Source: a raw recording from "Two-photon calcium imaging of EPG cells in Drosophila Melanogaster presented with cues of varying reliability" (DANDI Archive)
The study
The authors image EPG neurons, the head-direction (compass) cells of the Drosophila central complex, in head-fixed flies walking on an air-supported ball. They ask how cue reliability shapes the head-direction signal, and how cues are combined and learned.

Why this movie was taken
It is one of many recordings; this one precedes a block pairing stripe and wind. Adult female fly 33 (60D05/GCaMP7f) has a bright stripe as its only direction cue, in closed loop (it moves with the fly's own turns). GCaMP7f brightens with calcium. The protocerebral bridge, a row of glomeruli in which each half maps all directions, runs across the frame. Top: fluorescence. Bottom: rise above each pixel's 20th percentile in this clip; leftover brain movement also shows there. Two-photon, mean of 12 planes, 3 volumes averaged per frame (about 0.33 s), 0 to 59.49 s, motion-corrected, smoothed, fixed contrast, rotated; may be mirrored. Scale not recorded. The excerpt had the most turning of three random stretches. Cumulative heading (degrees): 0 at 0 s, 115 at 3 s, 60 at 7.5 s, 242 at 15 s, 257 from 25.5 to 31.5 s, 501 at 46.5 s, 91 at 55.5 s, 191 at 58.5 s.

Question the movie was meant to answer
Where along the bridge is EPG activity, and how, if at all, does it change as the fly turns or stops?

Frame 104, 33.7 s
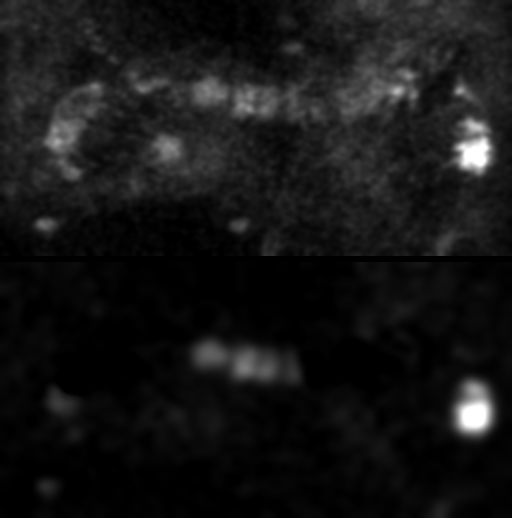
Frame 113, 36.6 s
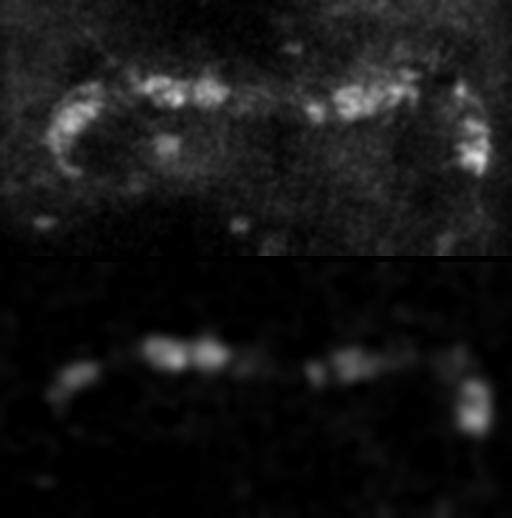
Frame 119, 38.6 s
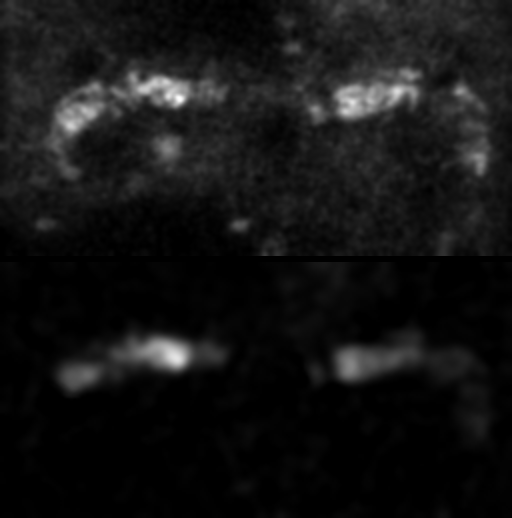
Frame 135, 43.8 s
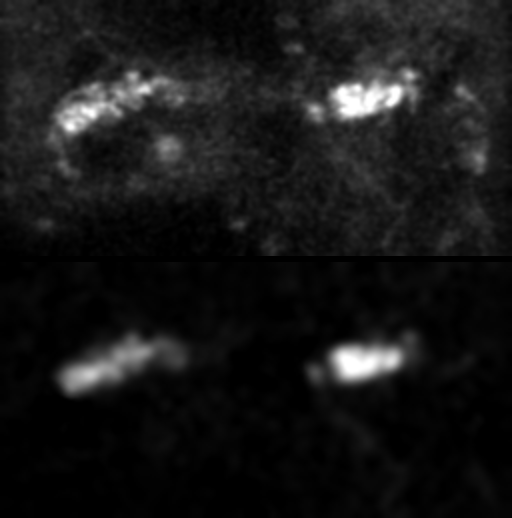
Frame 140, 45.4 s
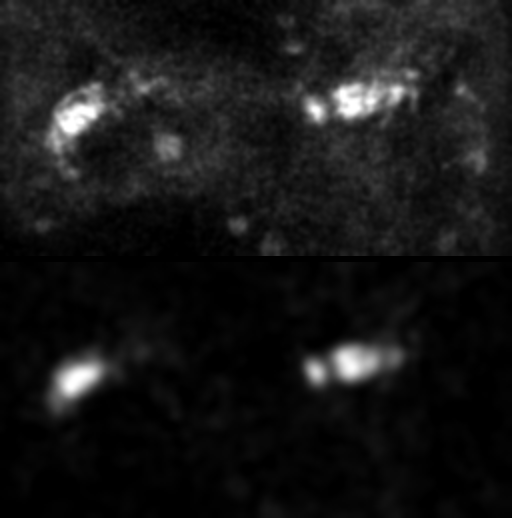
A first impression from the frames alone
Two bump positions coexist for over a second, then give way to one at an intermediate position. Seen: from 36.6 s the limb and a separate patch toward the midline are active together with a dim trough between them, and the opposite half shows a matching split (inner glomeruli and outer end). By 38.6 to 38.9 s the limb and the innermost glomerulus fade, the outer end is nearly gone, and activity in the limb's half centres between the two earlier sites. Established: strong ring competition should quickly leave one bump. Inference: an integrated position and a stripe-driven position may have coexisted and then been averaged, rather than one winning outright. Weakness: frames average three volumes, the fly was turning fast, and the trough may contain poorly sampled glomeruli.

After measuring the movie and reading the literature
Fly's compass briefly points two ways at once
In one turn by one fly, the internal compass showed two well-separated hills of activity for about two seconds: the old hill kept sliding while a second lit up far across the ring and then mostly faded.

Limits first: the claim rests on one sustained event in one fly. Single volumes, full-rate heading and an independently moved stripe were not available, so alternation within a frame is not excluded and the cause is untested.

EPG neurons form a ring whose single hill of activity marks heading; the bridge shows that hill once in each half. Here each half briefly holds two.

At frame 111 there is one hill near 282 deg. As the fly turns, this hill (B) slides to 246 at frame 113 and 216 at frame 118. From frame 113 a second hill (A) grows at 65-72 deg. In frames 114-118 both reach about 0.44-0.78 of full range in both halves, over a trough of 0.08-0.22. One von Mises explains 40-63% of variance, two explain 83-93%. Landmarks hold still and the trough glomeruli respond at other times. The observation is confirmed, with a correction: no new intermediate hill forms. B is the original hill and survives; A fades to a shoulder.

In this event B behaves like an integrator, with bump-plus-heading at 296-310 deg over a 53-deg turn. In the weaker event (frames 7-10) it did not: B moved about 12 deg for about 54 deg of heading, and A won. Both events recruit the same site at a similar heading, where the hill had also sat at frames 15-29. That fits a stripe-driven site, but A does not follow heading, and only 2 of about 4 visits to those headings split the hill. A favoured site on the ring is nearly as likely.

Calcium persistence is unlikely at a decay of 0.65 per frame, since both sites show fresh drive; at 0.85 three frames are ambiguous. Averaging is weak: the later offset (221) lies near the midpoint of 150 and 305, but in one event, through drift, with heading known every 1.5 s.

Processing: the 12-plane mean is unlikely to create a matching split in both halves; the three-volume average could mimic one by fast alternation. The excerpt had the most turning of three, which favours catching transitions, so no rate can be inferred.

No sustained split was found in 5 of 5 other movies; two of those flies barely turned and one movie defeated the detector.

The source passages I read do not describe it. The nearest opened paper, PMC9286743, models just such jumps for large imposed shifts and says experiments agree. What remains new is one case without a known cue shift, in which the old hill survives.

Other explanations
1. One hill switching within each averaged frame (0.1). For: three volumes (0.33 s) are averaged, and B is weakest in frame 117 when A is strongest. Against: it needs repeated jumps of about 150 deg over 2 s without filling the trough. Not excluded; single volumes needed.

2. One abrupt jump plus lingering calcium (main event 0.05). Plausible for frames 7-10, where B mostly declines (0.48, 0.56, 0.40, 0.32). Against in frames 113-118: B's leading edge rises and B ends brighter.

3. One broad hill with a poorly labelled middle (0.03). Against: normalisation leaves the trough, both halves agree, and the same glomeruli light up from frame 119. For: the hill is broad with an A shoulder from frame 120.

4. Movement or focus (0.02). Against: landmarks stable, matched change in both halves. One landmark does dim steadily.

Sub-rivals for why A lights up, given a real transition: stripe drive 0.45; an intrinsically favoured ring site 0.35 (same 60-75 deg site in 2 of 2 events, does not follow heading; but left unoccupied in later visits); neither 0.2. An early, still unsettled stripe map could underlie any of these: the clip starts about 32 s into the recording (volume 292 at 9.18 Hz), and the bump-heading relation is uneven (about 300 deg at heading 0-30, about 70 at 60-115). In closed loop stripe bearing and heading are one variable, so these cannot be separated.

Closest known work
NEAREST, PMC9286743 (passages opened): a ring-attractor model of the fly compass. For large shifts 'the bump first emerges in the new location and subsequently disappears at the initial location', a 'jump', changing over near 90 deg; it says similar effects were observed by Seelig & Jayaraman 2015 and Kim et al. 2017. Same: two sites coexist during a large transition. Different: there the shift is imposed and the new site wins. What is left as new: 1 sustained event without an imposed shift that I know of, in which the old hill keeps sliding and survives.

PMC5440168 (opened): cue jumps can reset the EPG bump; its 'two bumps' are one per bridge half.

PMC11365315 (opened): a model that averages small conflicts and is winner-take-all above about 1.4 rad; cites flies shown two stripes as winner-take-all. This speaks against averaging at about 150 deg.

PMC9477501 (opened): one bump per bridge half is normal; here each half has two.

PMC9584540 (opened): multi-bump theory; calls the fly single-bump.

PMC9729112 (opened): no matching passage.

Kim 2017 and Seelig 2015 were not found in the open set and not read; they may already contain this.

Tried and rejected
Landmark, saturation and repeated-frame checks: no artefact that explains the split. Per-position normalisation to fill the trough: it stays. Decay-subtracted drive at 0.65, 0.75 and 0.85: supports fresh drive at both sites at 0.65, weak in places at 0.75, ambiguous at 0.85. Two-hill search in five other movies: no sustained event, with an unreliable detector in fly 33's later movie. Frames 169-173 of the main movie: better fitted by two hills but contiguous, not counted. Whether A follows heading: it does not, though a fixed 20-110 deg window limits that test. Not runnable: single volumes, full-rate heading, stripe moved apart from heading.

